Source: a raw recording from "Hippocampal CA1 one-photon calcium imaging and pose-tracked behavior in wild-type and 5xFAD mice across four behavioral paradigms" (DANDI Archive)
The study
A collection of miniscope recordings from dorsal hippocampal CA1 of freely moving mice in three open-field paradigms and a contextual fear task, made for asking how CA1 cells represent place, movement, objects and context across days, genotypes and treatments.

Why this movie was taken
It is one recording of many, not chosen for what it shows. Wild-type male mouse H26, 8 months old, explores a 44 x 44 cm arena with four fixed objects, day 1 of 4. Neurons express GCaMP6s (brighter when calcium rises), imaged one-photon through a GRIN lens. Left: fluorescence at fixed contrast. Right: local dF/F above each pixel's 30th percentile, diffuse background removed, black 0 to white +26%; field-wide changes show only on the left. The clip lasts 59.52 s, starting 246 s into the session; 169 frames, each averaging 7 raw frames (about 0.35 s), rigidly motion-corrected. Pixels 2.53 µm. Compression leaves blocky texture. Scored behaviour: object 2 at 6.4-6.9 s; object 4 at 10.7-11.4 and 34.6-36.0 s; object 3 at 24.5-25.6 and 36.8-37.6 s; rearing at 43.3-43.9 and 55.5-56.6 s. Mean speed per 2 s is 2-14 cm/s.

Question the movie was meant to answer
Which spots in the field change brightness, when, and does any change coincide with the mouse's position, speed, rearing or object visits?

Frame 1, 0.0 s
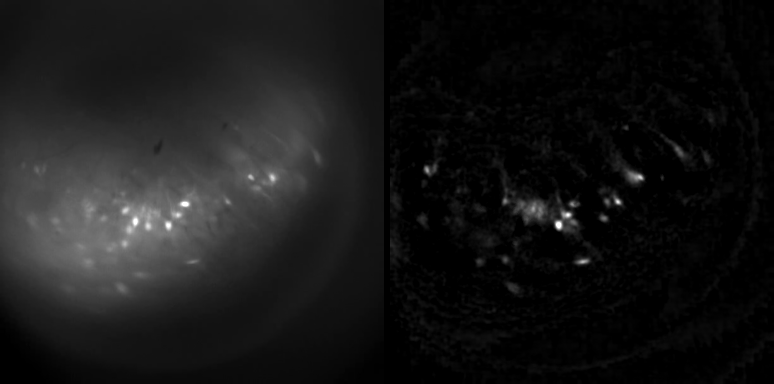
Dorsal CA1 pyramidal neurons are being watched here while the mouse explores an arena with four objects. Their somata normally pack into a thin layer, with basal dendrites on one side and apical dendrites on the other, and inputs from CA3 and entorhinal cortex drive them to fire sparsely, many only in particular places. Each burst opens voltage-gated calcium channels, and GCaMP6s brightens as calcium enters, then fades over a second or more, so each flash outlasts its spikes. The recording asks whether any cell's transients line up with place, speed, rearing or object visits.

A small subset of the population is already active or still decaying from earlier firing. Labelled cells form an arc across the lens field, and dF/F is strongest in a compact soma in the central cluster, with weaker neighbours and a few scattered cells. Other somata that are bright in raw fluorescence, including one toward the far end of the arc, are near baseline in dF/F, so their brightness probably reflects high resting indicator or expression. Tapered streaks trailing from some spots are probably dendrites or obliquely viewed cells. The hazy patch beside the cluster could be out-of-focus cells or neuropil. No object visit is scored yet, so this pattern is the starting reference.

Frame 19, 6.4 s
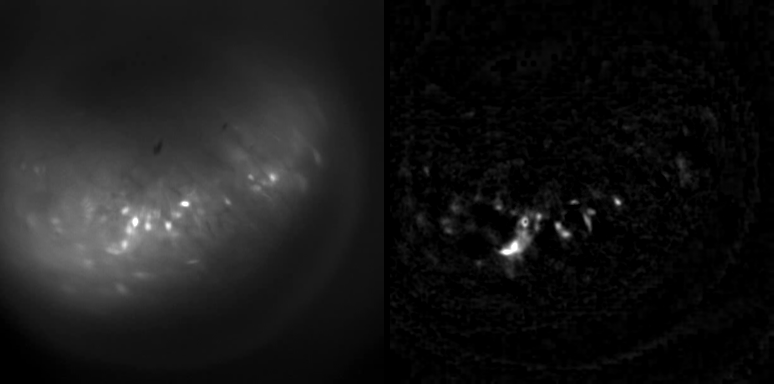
CA1 activity passes from one small set of neurons to another within seconds, as sparse coding predicts. By 0.7 s a cell or tight group beside the central cluster fires a strong burst: its soma saturates in dF/F and brightens in raw fluorescence, and faint processes light up on both sides, across the arc. That strengthens the dendrite reading of the streaks and fits pyramidal cells seen partly side-on, with apical and basal trees on opposite sides. The processes have mostly faded by 2.1 s, leaving several separate bright spots, so more than one cell probably contributed. The initially active soma dims more gradually, perhaps because it kept firing.

An elongated neighbour is active by 3.9 s, then a spot beside that first soma. At the cluster's opposite edge a source that rose weakly near 5 s climbs again from 6.0 s and nearly saturates at 6.4 s. The climb starts one frame before the scored object 2 visit, so approach or place fits at least as well as contact; one coincidence cannot separate these.

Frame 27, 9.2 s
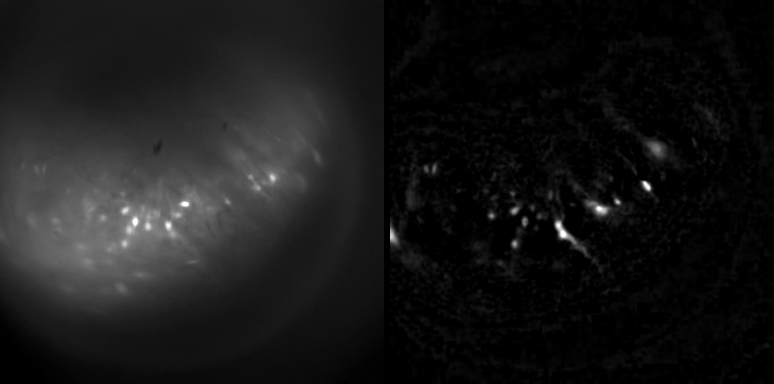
Two separated CA1 cells now burst almost together, after a lull in which the transient seen around the object 2 visit faded. That transient stays strong at 6.7 s, then falls sharply by 7.4 s, leaving a compact residual spot; part of this tail is GCaMP6s decay, so it cannot time the end of firing.

Between 8.1 and 8.9 s, a soma on the central cluster's far side, weakly active at 6.4 s, flares with a thick tapering process on one side and thin ones opposite. A second soma farther along the arc lights with fine diverging processes. This supports the side-on pyramidal reading: the thick process is probably an apical trunk and the fine ones basal dendrites, filled with calcium by back-propagating spikes. By 9.2 s, their processes dim while a cell between them and a hazy, probably out-of-focus source brighten. These bursts fall between scored visits, so object contact is not required; place or speed remains possible.

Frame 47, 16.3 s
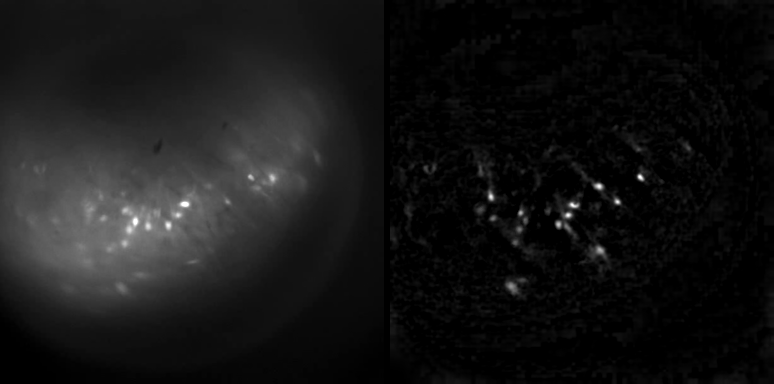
CA1 activity shifts from a tight local group to a dispersed set of cells. The 9.2 s transients have largely decayed by 10.3 s. From 11.0-11.3 s, during the object 4 visit, adjacent somata in the central cluster brighten together, with haze between them that may be neuropil or out-of-focus cells. They stay elevated to 13.8 s, outlasting the visit through continued firing, slow GCaMP6s decay or both. Shared input could explain this, but so could place or speed.

Single cells then burst in turn. At 12.8 s a soma beside the group flares with a thick, curved process. It points opposite to the one at 9.2 s, so my apical/basal assignment from thickness now looks unsafe. A soma with a long inner-side process follows at 13.1 s, and an adjacent neighbour of the curved-process cell, bearing a forked process, at 14.2 s. A neighbour of the earlier far-arc burster peaks near 13.1 s and remains active.

At 15.6 s two somata about 160 µm apart, across the layer from each other, saturate in the same frame and are fading by 16.3 s. No visit is scored then, so contact alone cannot explain these bursts.

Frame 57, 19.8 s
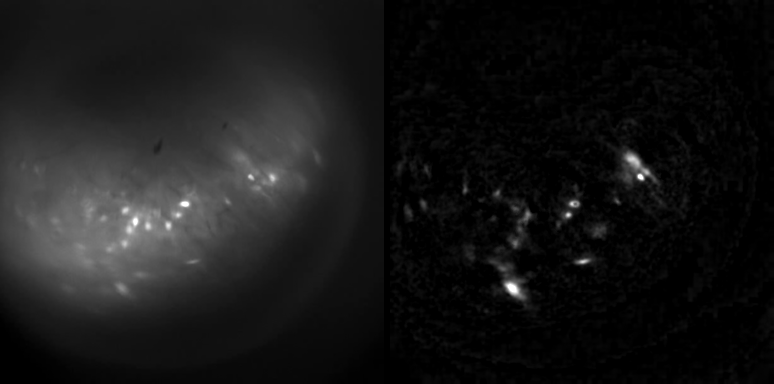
Activity in CA1 moves in steps, first to the far arm of the arc and then to the opposite, outer edge of the field. By 17.0 s a neuron beside the already active far-arc soma bursts so strongly that soma and processes on both sides saturate dF/F and brighten the raw image, as expected if back-propagating spikes carry calcium into the dendrites. The distal processes dim by 18.1 s, ahead of the soma. At 18.8 s a second peak appears along the same streak, probably an overlapping neighbour, leaving haze and the compact soma by 19.8 s.

A slender cell lying across the dendritic streaks peaks around 18.8-19.1 s; it could be an interneuron or a tilted pyramidal cell. An outer-edge source, weakly active since about 13.5 s, climbs from 18.8 s and saturates by 19.8 s, a build-up over about a second that suggests repeated firing. The brightest central soma shows a ring in dF/F. Its raw signal sits at the intensity ceiling throughout, so a clipped centre explains the ring better than nucleus-excluded GCaMP6s.

No object visit or rearing is scored here, so these bursts need neither.

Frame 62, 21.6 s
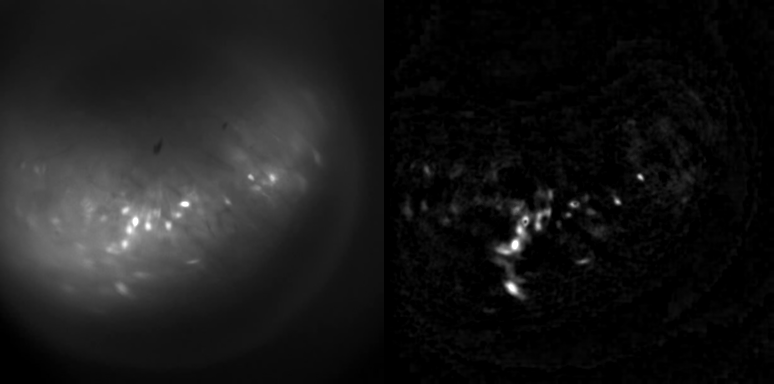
CA1 activity shifts back to the central cluster as a group of neighbouring neurons ramps up together while the far-arc event ends. From about 20.2 s, a soma at the cluster's outer side brightens steadily until it saturates dF/F at 21.6 s, with a curved process or overlapping neighbour lighting beside it. Adjacent somata follow, most clearly after 20.9 s, and the group also brightens in raw fluorescence. This build-up over about a second suggests repeated firing whose calcium sums in GCaMP6s; shared input is possible, though scattered light may exaggerate the synchrony.

The far-arc haze is nearly gone by 21.6 s and its compact soma is weaker, while a small cell between there and the cluster turns on. The outer-edge source stays strong, so it probably keeps firing.

A second ring, faintly visible near 5 s, returns in another soma whose raw signal is at the intensity ceiling, whereas dimmer cells fill solidly; this again favours clipping over nuclear exclusion. No object visit is scored here; the next begins at 24.5 s.

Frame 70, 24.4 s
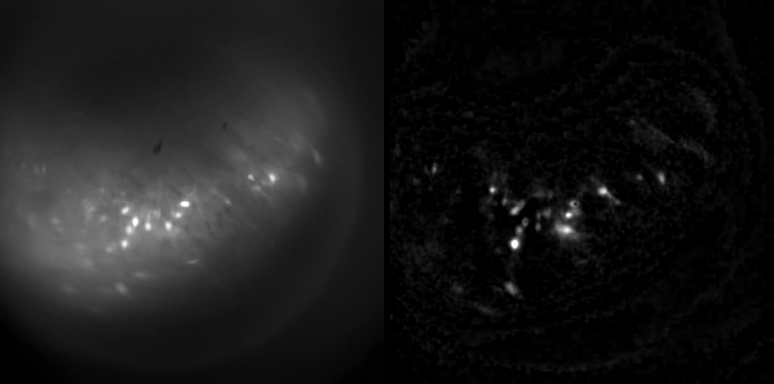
CA1 hands activity from the central group to cells on its far-arc side just before the object 3 visit, while one neuron stays active throughout. The soma at the cluster's outer side remains near saturation from 21.6 to 24.4 s as its neighbours fade. That is long for the decay of one GCaMP6s transient, so it probably keeps firing. The outer-edge source declines steadily after 22.0 s.

Near the arc's far end, a tapered cell flares by 22.7 s, then fades by 24.1 s, leaving faint streaks that are probably dendrites. By 24.4 s, a compact soma and a hazy source beside the cluster have brightened, along with a soma bearing a fine process farther along. The haze may be an out-of-focus cell or several overlapping ones. These rises precede scored contact at 24.5 s, so approach, place or speed could explain them as well as the object.

The two rings persist as dF/F falls, while the near-saturated outer soma fills solidly, which further favours clipping.

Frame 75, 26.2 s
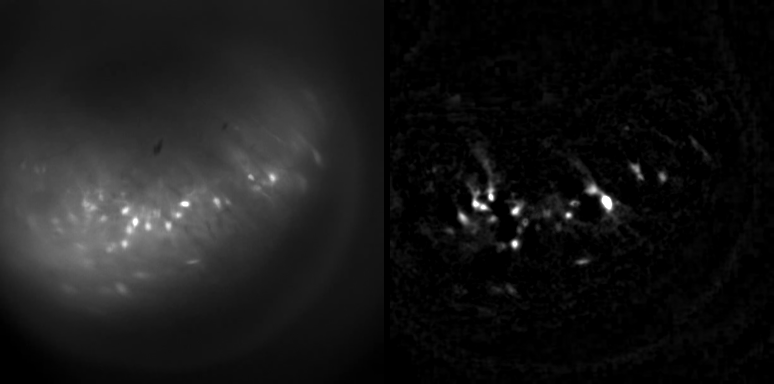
CA1 activity turns over during the object 3 visit and spreads to both sides of the central cluster. The hazy source that rose before contact fades through the visit. By 25.2 s a far-arc neuron bursts, with two thin processes converging on its soma and finer ones opposite by 25.5 s. This fits calcium entering a forked dendrite with back-propagating spikes, though two overlapping cells could look the same. Its processes and soma dim by 26.2 s.

A second neuron, nearer the cluster, rises at 25.9 s and saturates dF/F at 26.2 s, brightening in raw fluorescence, with a side lobe and faint streak that may be its dendrite or a neighbour. On the cluster's other side, a group recruited from 24.8 s grows, and a curved process fills. These strongest late rises follow the visit's end at 25.6 s, so departure, place or speed fits as well as the object.

The outer soma is only slowly dimming. The dark gaps around bright cells probably come from background removal and do not show inhibition.

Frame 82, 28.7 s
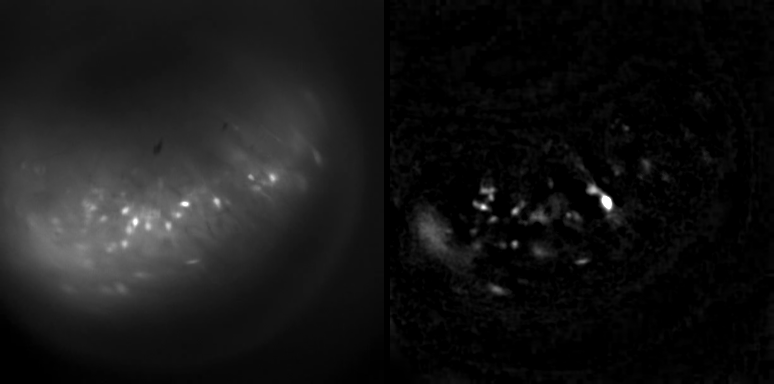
One CA1 neuron now dominates while most of its neighbours go quiet after the object 3 visit. The cell that burst near the cluster at 26.2 s still saturates dF/F at 28.7 s and remains bright in raw fluorescence. Its side lobe stays lit too, so it probably keeps firing, although clipping could hide a slow decay. The mouse has been in the arena's centre zone since 24.7 s, before the cell fired, so a place-field traversal there would fit, but one pass cannot show it. The group on the cluster's other side declines, its curved process fading by 28.3 s, and the long-active outer soma is now dim.

Between these cells, a haze builds until about 27.6-28.0 s, with fine streaks fanning outward, then breaks up. This looks like overlapping dendrites, probably of out-of-focus cells. At 28.3 s a much larger patch appears beyond the cluster's end, strengthening by 28.7 s in both views. It is too broad for one focused soma: pooled neuropil or out-of-focus activity is likely, though tissue movement in depth could contribute. No visit or rearing is scored here.

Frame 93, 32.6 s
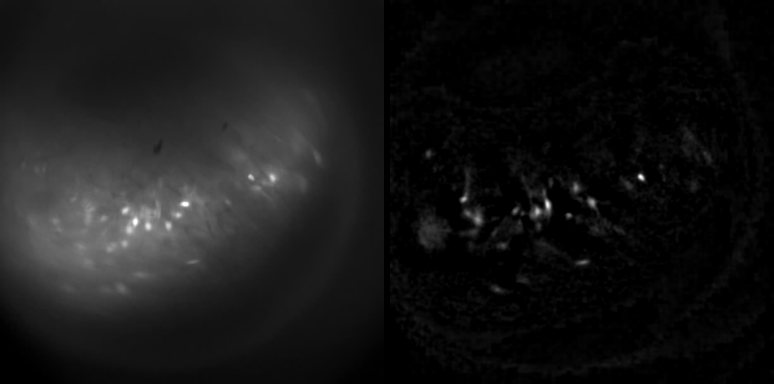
CA1 activity passes from the long-dominant neuron to cells in the central cluster, again with no visit or rearing scored. The dominant cell loses its side lobe and streak by 30.1 s, when its raw soma signal is still about a third of peak, and the soma is weak by 31.2 s. This fits firing that slows or stops, followed by GCaMP6s decay, with calcium clearing faster outside the soma.

A cluster soma brightens at 30.1 s. Its immediate neighbour then builds from 30.5 s and peaks near 31.9 s with a forked process toward the arc's inner side, faintly visible in raw fluorescence. Position and fork match the neuron that burst at 14.2 s, so this is probably the same cell firing again. By 32.6 s fork and soma have both fallen to about half in raw fluorescence, so this dendrite clears no faster than its soma. Near 31.9 s another cell lights with a long, fine streak toward the outer side, probably its dendrite on the opposite side.

The compact far-arc soma that was active near 13 s also strengthens and stays active. The broad patch fades gradually but persists to 32.6 s, making a brief movement less likely than sustained out-of-focus or neuropil activity.

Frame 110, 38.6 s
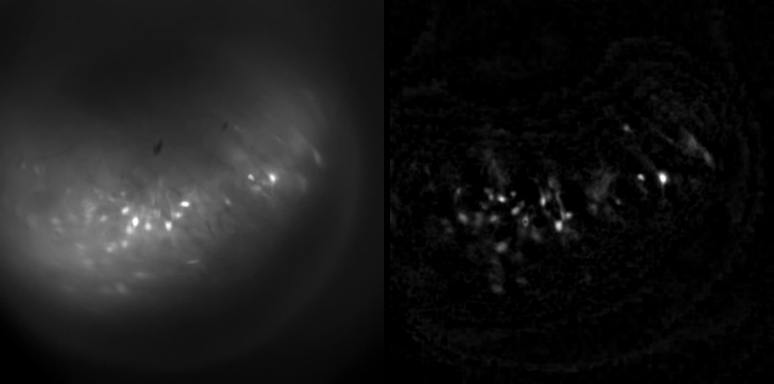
CA1 activity thins after 32.6 s, then recruits one dominant neuron around the second object 4 visit and others as the mouse moves to object 3. A diffuse source on the cluster's outer side is already up at 33.7 s, before contact at 34.6 s. At 35.1 s a soma there saturates dF/F, with a process toward the outer side and a faint fan toward the inner side, as a soma on the cluster's opposite side fires too. The outer-side soma stays saturated at 36.5 s, after the visit ends, and is nearly gone by 38.6 s. The early rise fits approach or place as well as the object. The sources strongly active around the first object 4 visit mostly stay dark now, so a fixed response to that object gains little support.

Beside it, the first seconds' central soma builds from 36.5 s and is bright at 37.6 s, its long inner-side process filled, probably by back-propagating spikes. A far-arc soma, distinct from the one active near 32 s, ramps from about 36 s and saturates at 38.6 s, after the object 3 visit. A separate hazy far-arc source flares at 33.7 s without contact. The broad patch from 28.3 s has faded.

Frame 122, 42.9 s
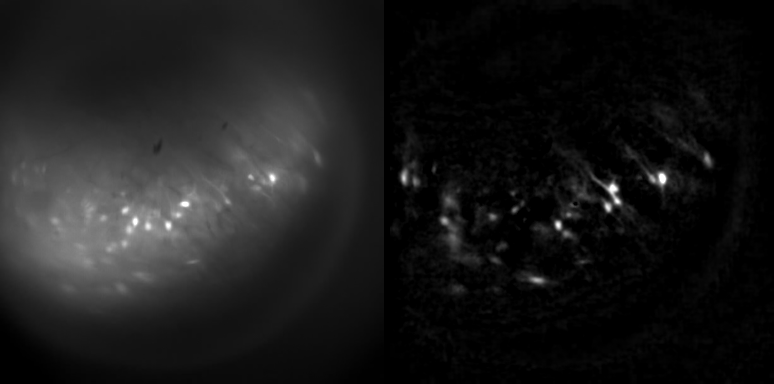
CA1 quiets, then many neurons fire nearly together just before the mouse rears. After 38.6 s the haze thins, but two cluster somata rebrighten to a peak near 40.0 s; one then fades while the other holds, and the far-arc soma stays saturated, so these last two probably keep firing. By 42.2 s, within about 0.7 s, several cells along the far arm light with long inner-side processes, as expected if bursts send spikes back into dendrites. The pair nearest the cluster strengthens by 42.5 s, and cells at the arc's opposite end join at 42.9 s.

An elongated cell on the outer side leads slightly, rising at 41.8 s and peaking at 42.2 s, with processes running along the layer rather than across it; by 42.9 s it has lost over a third of its dF/F. It could be a horizontal interneuron, though shape alone cannot identify it.

The breadth suggests shared drive. A sharp-wave ripple is possible, but frames this slow cannot resolve one. Rearing is scored only from 43.3 s, so preparation, a speed change or place could also explain it.

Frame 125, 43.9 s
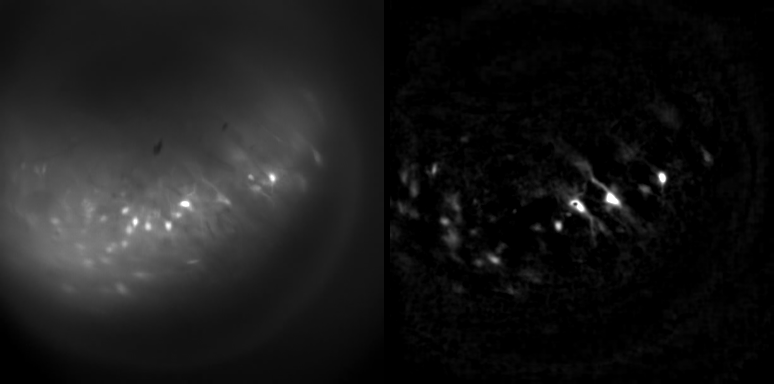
CA1 activity narrows from the broad pre-rearing burst to two strongly active neurons around the rearing bout. In the tight group nearest the cluster, one soma takes over by 43.2 s, saturating dF/F as its immediate neighbours dim. Its kinked inner-side process stays lit to 43.9 s, so it probably keeps firing. This rise just precedes scored rearing at 43.3 s.

A second soma, at the cluster's near edge, switches on between 43.2 and 43.6 s, during rearing. By 43.9 s it is brighter, with forked processes toward the outer side and a fine one opposite, as expected if back-propagating spikes load both dendritic trees. Rearing, place or shared input could explain it; one bout cannot decide. The dark hole in it is a spot where raw signal is clipped throughout.

The far-arm dendrites and the outer elongated cell fade, while the far-arc soma persists.

Raw fluorescence across the whole field also climbs, to about 12% above its typical level at 43.6 s, then drops at 43.9 s. The unlabelled rim brightens too, so this is not only focused neurons; pooled neuropil, blood volume or movement of brain or lens could contribute.

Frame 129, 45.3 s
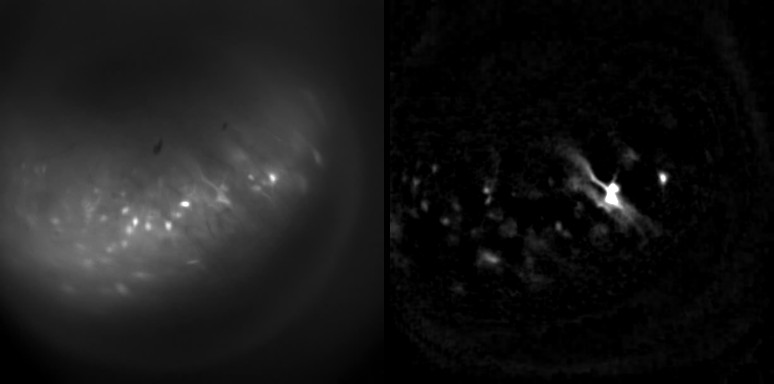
CA1 activity narrows further after rearing ends at 43.9 s, down to one tight group of neurons that keeps building while the rearing-onset cell switches off. That cell, at the cluster's near edge, starts dimming by 44.3 s along with its outer-side fork, and is almost gone by 45.3 s. This fits a short burst followed by GCaMP6s decay. Its timing matches the bout, but place could explain it equally well.

The neighbouring dominant soma stays saturated, and its kinked inner-side process brightens and thickens, faintly visible in raw fluorescence too, so it probably keeps firing. From 44.6 s a second lobe grows beside it and saturates by 45.0 s, with its own fine process; this is probably an adjacent cell joining in. A second inner-side band and outer-side haze spread as well, suggesting several overlapping dendritic trees. Because this activity outlasts rearing, posture alone cannot explain it; shared place input or local co-activation are possible. The far-arc soma persists, slightly weaker.

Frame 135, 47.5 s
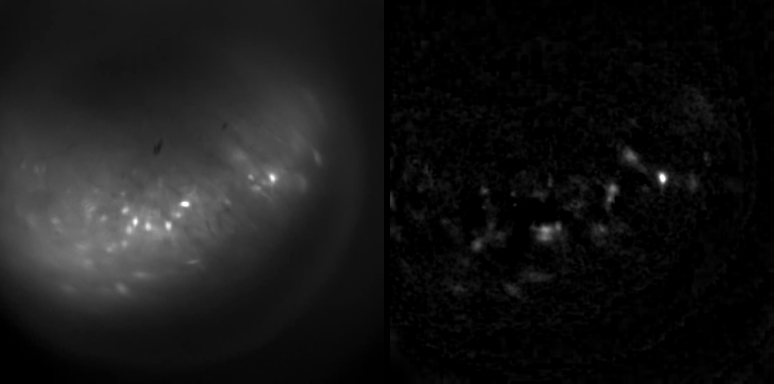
The tight group of CA1 neurons that outlasted rearing now stops bursting, and activity falls to a low, scattered level. The group still saturates dF/F at 45.7 s with its dendrites filled. By 46.1 s the outer-side haze has lost more than half its raw signal while the somata keep most of theirs, which fits faster calcium clearance in thin processes once back-propagating spikes cease. The inner-side processes instead fade roughly in step with the somata, whose clipped dF/F hides their early decline; all are weak by 47.5 s. As saturation lifts, the mass separates into two or three stacked lobes, supporting several adjacent cells firing together. The group grew while the mouse was in the centre zone (44.0-45.5 s) and declines as it enters a corner at 45.8 s, so a place signal would fit, though one pass cannot show it.

In the central cluster, a soma switches on by 46.1 s beside a weakly active neighbour; the pair holds to 47.1 s, then becomes dimmer and broader. The far-arc soma persists, so it probably keeps firing. A hazy source on its inner side fades, then returns at 47.5 s with a tail toward it, either its dendrite or another cell.

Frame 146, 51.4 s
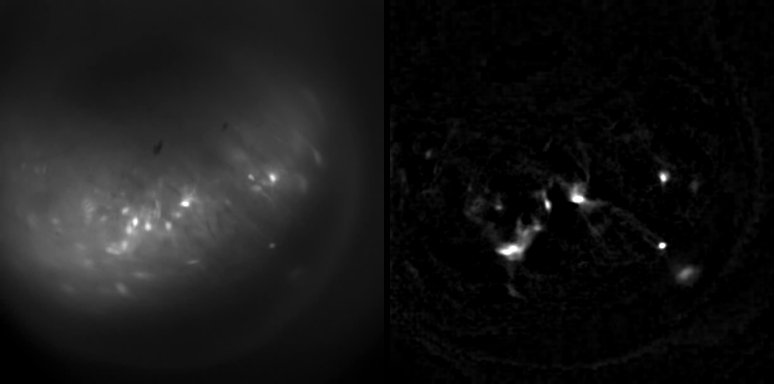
CA1 falls nearly quiet until 48.9 s, then recruits several neurons in two steps, with no visit or rearing scored. The far-arc soma persists throughout. By 49.6 s a source at the cluster's near edge lights with streaks on both sides, and by 50.0 s a slender soma fills a forked inner-side process. Its position and fork match the bursts at 14.2 and 31.9 s, so it is probably the same cell; it now fires with the mouse by the wall, whereas at 31.9 s the mouse was in the centre. By 51.4 s a compact soma saturates at the base of the near-edge source, its long outer-side branches visible. This is either renewed bursting or an overlapping neighbour. Its centre lies about 18 µm from the rearing-onset cell's and its branches take other paths, so it is probably a different neuron, although clipped signal between them blurs the boundary. An outer-side cluster group also flares, with a curved process.

A previously dark, compact source appears by 50.0 s well outside the layer and rises and falls with a hazy one about 95 µm beyond it. It could be an interneuron recruited by pyramidal firing, though the branches reaching toward it may merely overlap in projection and do not show a connection.

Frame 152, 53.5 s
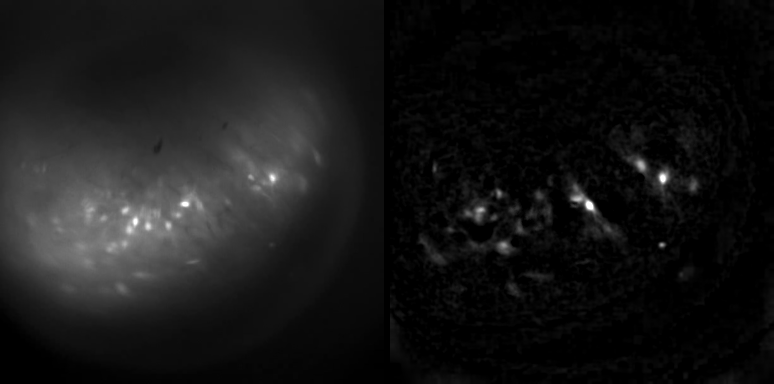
CA1 lets one set of bursts decay, then switches abruptly to new neurons at 53.5 s, with no visit or rearing scored. From 51.4 to 53.1 s the near-edge soma loses its long outer-side branches first and shrinks more slowly, and the outer-side cluster group dims with its curved process. This fits firing that slows or stops, followed by GCaMP6s decay.

Within one frame, a compact soma right beside the fading one saturates, with a straight process on each side, probably dendrites loaded by back-propagating spikes. Its centre lies about 34 µm from the fading soma's and 27 µm from the rearing-onset cell's, so this edge probably holds at least three separate active sources that take turns.

Next to the persistent far-arc soma, haze appears by 52.8-53.1 s and a second source flares at 53.5 s. The isolated compact source outside the layer fades over about 2 s with the first near-edge cell and does not rebrighten with its neighbour's burst, so general recruitment by local pyramidal firing gains no support.

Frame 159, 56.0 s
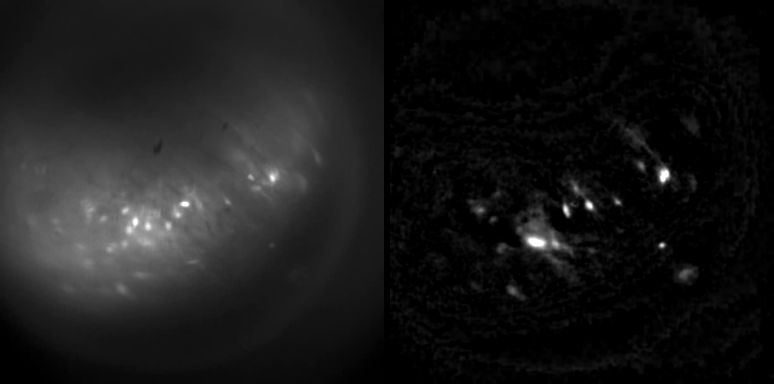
CA1 swaps its dominant neuron as the mouse starts its second scored rear at 55.5 s. The near-edge soma, saturated since 53.5 s, loses its outer-side process first, keeps an inner-side one to 55.3 s, then shrinks through the bout. The cluster's outer-side haze, faint from 53.9 s, strengthens by 55.3 s, before rearing. A small soma with an outer-side process emerges from it at 55.6 s; by 56.0 s its neighbour saturates dF/F. A slender near-edge soma also switches on at 56.0 s. The far-arc soma intensifies with a streaked inner-side process, probably renewed bursting.

At the first rear, a near-edge cell switched on; here the leading near-edge cell is already declining and a different site takes over, so a fixed rearing response in single cells gains little support. Raw fluorescence over the whole field, rim included, does rise by more than a tenth from 54.9 to 55.6 s, as it did around the first rear. That could reflect pooled activity, blood volume or head movement. Both rears are in a corner, so place or arousal remains possible.

The isolated source outside the layer, nearly dark at 55.3 s, rebrightens with these bursts, partly reviving the recruited-interneuron idea, though rearing-related input could drive both.

